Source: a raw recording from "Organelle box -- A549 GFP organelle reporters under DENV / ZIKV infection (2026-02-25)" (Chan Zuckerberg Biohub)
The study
Live A549 human lung adenocarcinoma cells, each well carrying one GFP-tagged organelle marker, were imaged in 3D every 6 h on a spinning-disk confocal in two uninfected wells, a Dengue-virus well and a Zika-virus well. The collection allows organelles and cell appearance to be compared across these conditions.

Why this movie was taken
It is one of 9 fields from the Zika well (D5) with this marker, not chosen for what it shows. Left panel: GFP-tagged GOLGA2, a Golgi marker, as a maximum projection that may not span the cells' whole depth, shown with gamma 0.7 and fixed contrast; the brightest parts can saturate. Only a minority of cells on this plate appear to carry the tag. Right panel: label-free phase of the same field, one plane. No channel reports which cells are infected. There are 4 frames, at 0, 6, 12 and 18 h after the first; filming began a few hours after virus was added, dose not given. Scale 0.352 µm per pixel. Cells can move, divide or detach unseen between frames. Bleaching, drift and focus were not corrected.

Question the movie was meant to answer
In a well given Zika virus, do the Golgi marker's brightness, shape or position and the cells' number or appearance change over 18 h, or stay the same?

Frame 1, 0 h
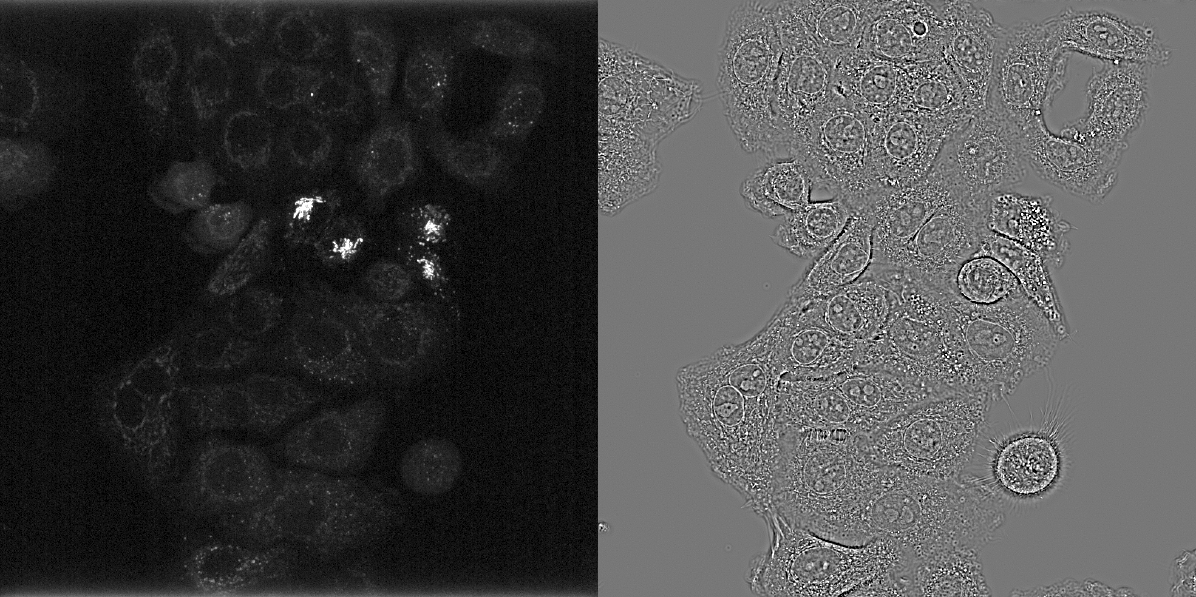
These A549 cells form an epithelial island, and four of them carry enough GFP-tagged GOLGA2 (GM130) to show a clear Golgi. GM130 is a matrix protein on the cis face, where cargo arrives from the ER; it helps tether incoming vesicles and, by recruiting GRASP65, link stacks into a ribbon (PMC4726779), which microtubules and dynein normally gather beside the nucleus. Zika virus replicates on ER-derived membranes, and its particles mature through the Golgi. In other cell lines GM130 spreads through the cytoplasm by 48 h of Zika infection (PMC8648732), so the experiment asks whether the ribbon holds here.

A few hours after virus was added, two neighbouring tagged cells inside the island have compact ribbons of short, joined elements, the expected interphase form. Two others at the free margin have a central cluster surrounded by scattered puncta, so their Golgi is looser, and the upper of these is already packed with coarse granules. That could reflect early infection, stress, tag overexpression or ordinary variation; nothing here identifies infected cells. The faint perinuclear haze and specks in the remaining cells are probably mostly autofluorescence rather than Golgi.

Most cells are spread and joined, with clear nuclei and nucleoli. A round cell beside the island, held by radiating retraction fibres, shows no nuclear outline and is probably in mitosis. Another rounded cell, next to the marginal pair, still has a clear nucleus, so it is in interphase and only loosely spread. Widespread cell damage is not evident.

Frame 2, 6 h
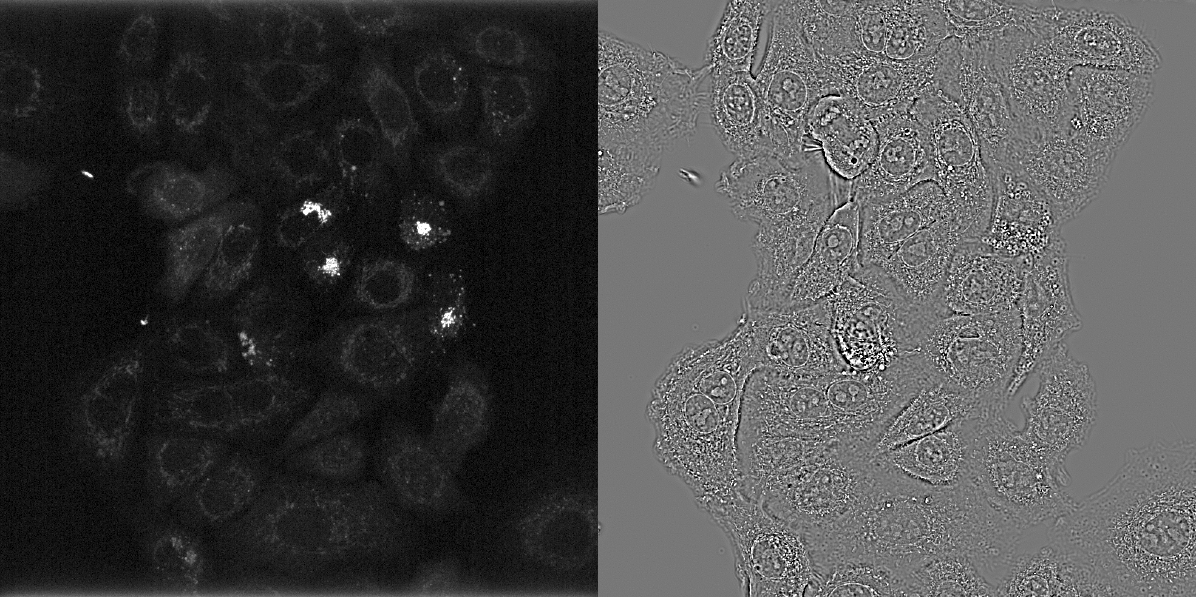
The four strongly tagged cells keep a clustered Golgi, so these cells show no wholesale dispersal. In the inside pair, one GM130 ribbon now curves along its nucleus while the other has contracted into a knot of granules. The marginal pair has moved apart, their Golgi centres going from about 15 to 33 µm; the upper cell's Golgi is a denser central mass, but both cells keep peripheral puncta. Microtubule-based repositioning as cells move could produce these shifts, and the scatter need not mean infection.

A coarsely granular body in the island's centre now carries a dimmer, clumped signal. It could be weakly tagged Golgi or autofluorescent lysosomes in a stressed or dying cell; Zika can vacuolate cells in other systems (PMC6971992), but that link is a guess here.

The island is growing and spreading, so the cell cycle runs on in many of its cells. In its upper part one cell is caught late in division, with two condensed chromatin masses roughly 15 µm apart and no nuclear outlines. Lower down, two small wedge-shaped cells meet along a cleft where one spread cell lay, probably its daughters. The round cell with retraction fibres is gone, and two spread cells lie nearby, probably its daughters too, though neither of these divisions was seen. The rounded cell beside the marginal pair has flattened into the sheet, and the island's upper gap has closed.

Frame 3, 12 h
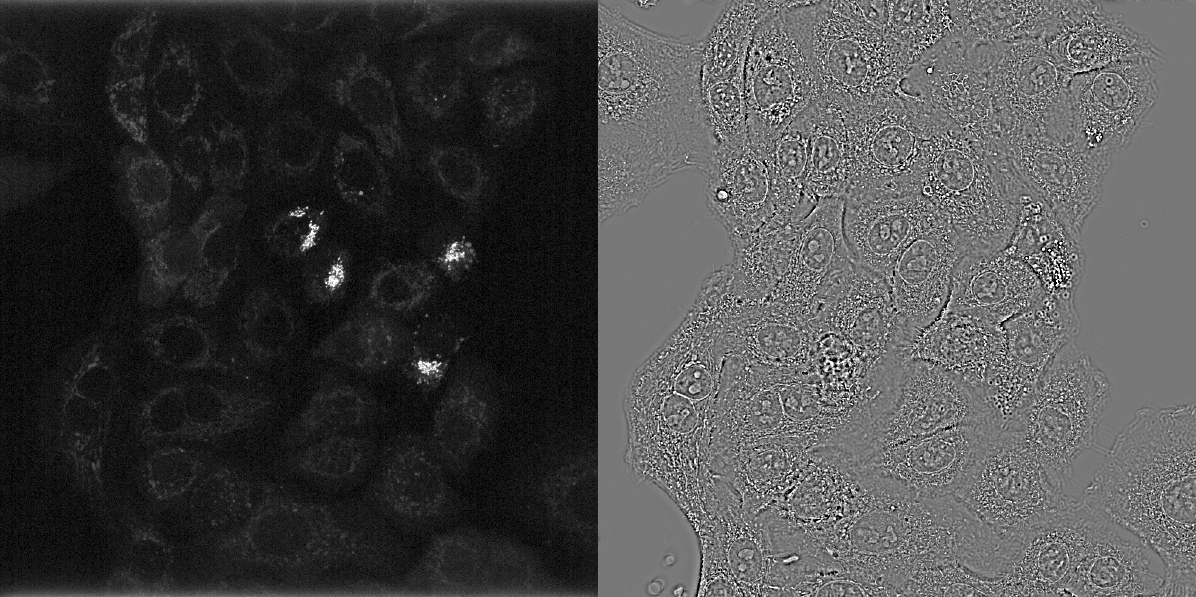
The four strongly tagged cells keep a perinuclear Golgi, but its ribbon is being remodelled. In the upper inside cell, GM130 now forms a long band on one side of the nucleus and a separate patch at its top. Its neighbour's knot has stretched into a granular strip. The upper marginal cell's dense mass has loosened into a broader cluster with fewer distant puncta, while the lower cell keeps some scatter. Changes in ribbon linkage or microtubule-based positioning could do this; there is no shared dispersal, the change Zika causes in other cell lines.

The coarse granules in the island's centre have become large rounded inclusions without the clumped signal. An intact nucleus ringed by normal haze lies right beside them, so they may be the remains of a dying cell lying on or taken up by a healthy neighbour; a single vacuolated cell is the alternative, and the signal may have left the imaged depth. Lower in the island, a cell that was flat and smooth at 6 h has contracted and turned coarsely granular, a likely early sign of stress. The upper marginal tagged cell is still packed with coarse granules, as it was from the start; its infection status is unknown.

The cell that was dividing has become two small adjacent cells with re-formed nuclei, so that division was completed. Proliferation therefore continues, and most of the island still looks healthy.

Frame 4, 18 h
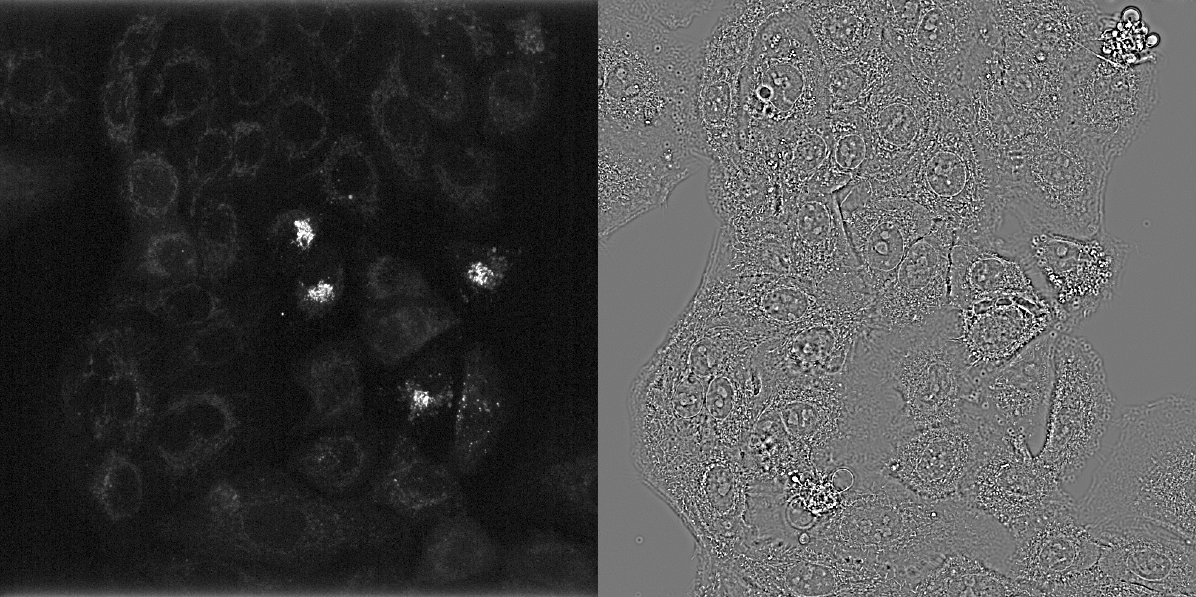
The Golgi holds together in all four strongly tagged cells while damage appears elsewhere in the island. In the upper inside cell, GM130's band and separate patch are now one compact knot beside the nucleus, so their separation was reversible, probably through relinking or microtubule-based gathering. Its neighbour's strip has widened. The upper marginal cell keeps a dense cluster despite many rounded inclusions; the lower one's strip has become a compact core with puncta around it, about as scattered overall as at 0 h. A cell next to it shows new bright scattered specks, either weakly tagged Golgi fragments or autofluorescent lysosomes.

Two shrunken, blebbed bodies look like dying cells. The one at the upper outer edge replaces a cell that had a clear nucleus 6 h earlier; the one in the lower part lies where a cell had contracted and turned granular by 12 h. A cell in the upper part holds a vacuole about 4 µm across beside an intact nucleus. A cleft has opened beside the upper marginal cell, and a neighbouring cell has contracted; its stronger diffuse haze may simply reflect thickness. The central inclusions cannot be followed with certainty: smaller ones now overlie a cell with a visible nucleus.

Zika could cause this late damage, as could other stress. Against a simple viral reading, wild-type A549 cells kept their confluence for six days after low-dose Zika in another study (PMC7349056), but the dose here is unknown. Over 18 h, Golgi shape varies cell by cell without shared dispersal or clear dimming, though saturation could hide brightness changes.

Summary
GM130 on the cis-Golgi helps tether vesicles arriving from the ER and link stacks into a ribbon, which microtubules and dynein normally hold beside the nucleus. Four A549 cells carry enough tag to follow this. At 0 h the inside pair has compact ribbons, while the marginal pair has a central cluster with scattered puncta. In the upper inside cell, the Golgi curves along the nucleus at 6 h, forms a band plus a separate patch at 12 h and gathers into a knot at 18 h. Its neighbour goes from ribbon to knot to strip to a broader cluster. The upper marginal cell's Golgi gathers by 6 h and stays clustered; the lower one keeps a core with surrounding puncta while the two cells move apart.

The island spreads and closes a gap by 6 h. One cell is caught dividing at 6 h and is two cells at 12 h; two other probable daughter pairs appear by 6 h. Coarse inclusions in the centre at 6–12 h lie beside an intact nucleus. By 18 h two blebbed bodies suggest cell death; one lies where a cell had contracted and turned granular by 12 h.

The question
The movie answers this partly. Golgi shape and position change between every pair of frames, but differently in each cell; all four strongly tagged cells keep a clustered Golgi at 18 h. Fields from the two uninfected wells show similar arcs, split patches and clusters with puncta, and rounded dividing cells there scatter the marker into dots, so dispersal would have been visible here. In other cell lines Zika spreads GM130 by 48 h (PMC8648732), later than this filming reaches. There is no clear dimming, although saturation, bleaching and focus prevent a firm reading. Cells do not disappear overall: they cover about 64% of the field at 0 h and 86% at 18 h, against about 66–69% rising to 87–97% in three uninfected fields, and they can cross the field edge. Appearance changes locally, with blebbed, strongly refractile bodies at 18 h. Similar bodies occur in two other Zika-well fields and were not found in those three uninfected fields, though coarsely granular cells were. That makes death in the Zika well more suggestive, but fields of one well are not independent and no marker shows infection. Four tagged cells, possibly uninfected, cannot exclude a Golgi effect.

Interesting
1. The upper marginal cell is already coarsely granular at 0 h, and its Golgi becomes more gathered by 6 h. Its inclusions may therefore reflect earlier stress or tag overexpression rather than late infection; granular cells also occur without virus. The early granularity is clear, its cause unknown. LAMP1 and lipid-droplet labels, with Zika envelope staining afterwards, would help separate these.

2. The central body carries a clumped signal at 6 h, which is absent where large inclusions lie beside an intact nucleus at 12 h. This could be a dying cell taken up by its neighbour, since airway epithelial cells can ingest apoptotic cells (PMC7448217), a vacuolated cell that lost its Golgi signal, or movement out of depth. Zika causes ER-derived vacuoles in other cells (PMC6971992), but I have low confidence in that link here. Full-depth imaging every 30 min with membrane, ER and viral markers would test it.

3. The adjacent inside cells, perhaps sisters, reshape their Golgi differently, and one apparent separation reverses between 12 and 18 h. Ribbon linkage may be dynamic, or the pieces may have stayed connected below detection. The reshaping is clear, its mechanism uncertain. FRAP of a Golgi enzyme, which reports ribbon continuity (PMC4726779), with faster imaging and microtubule perturbation, could distinguish relinking from repositioning.

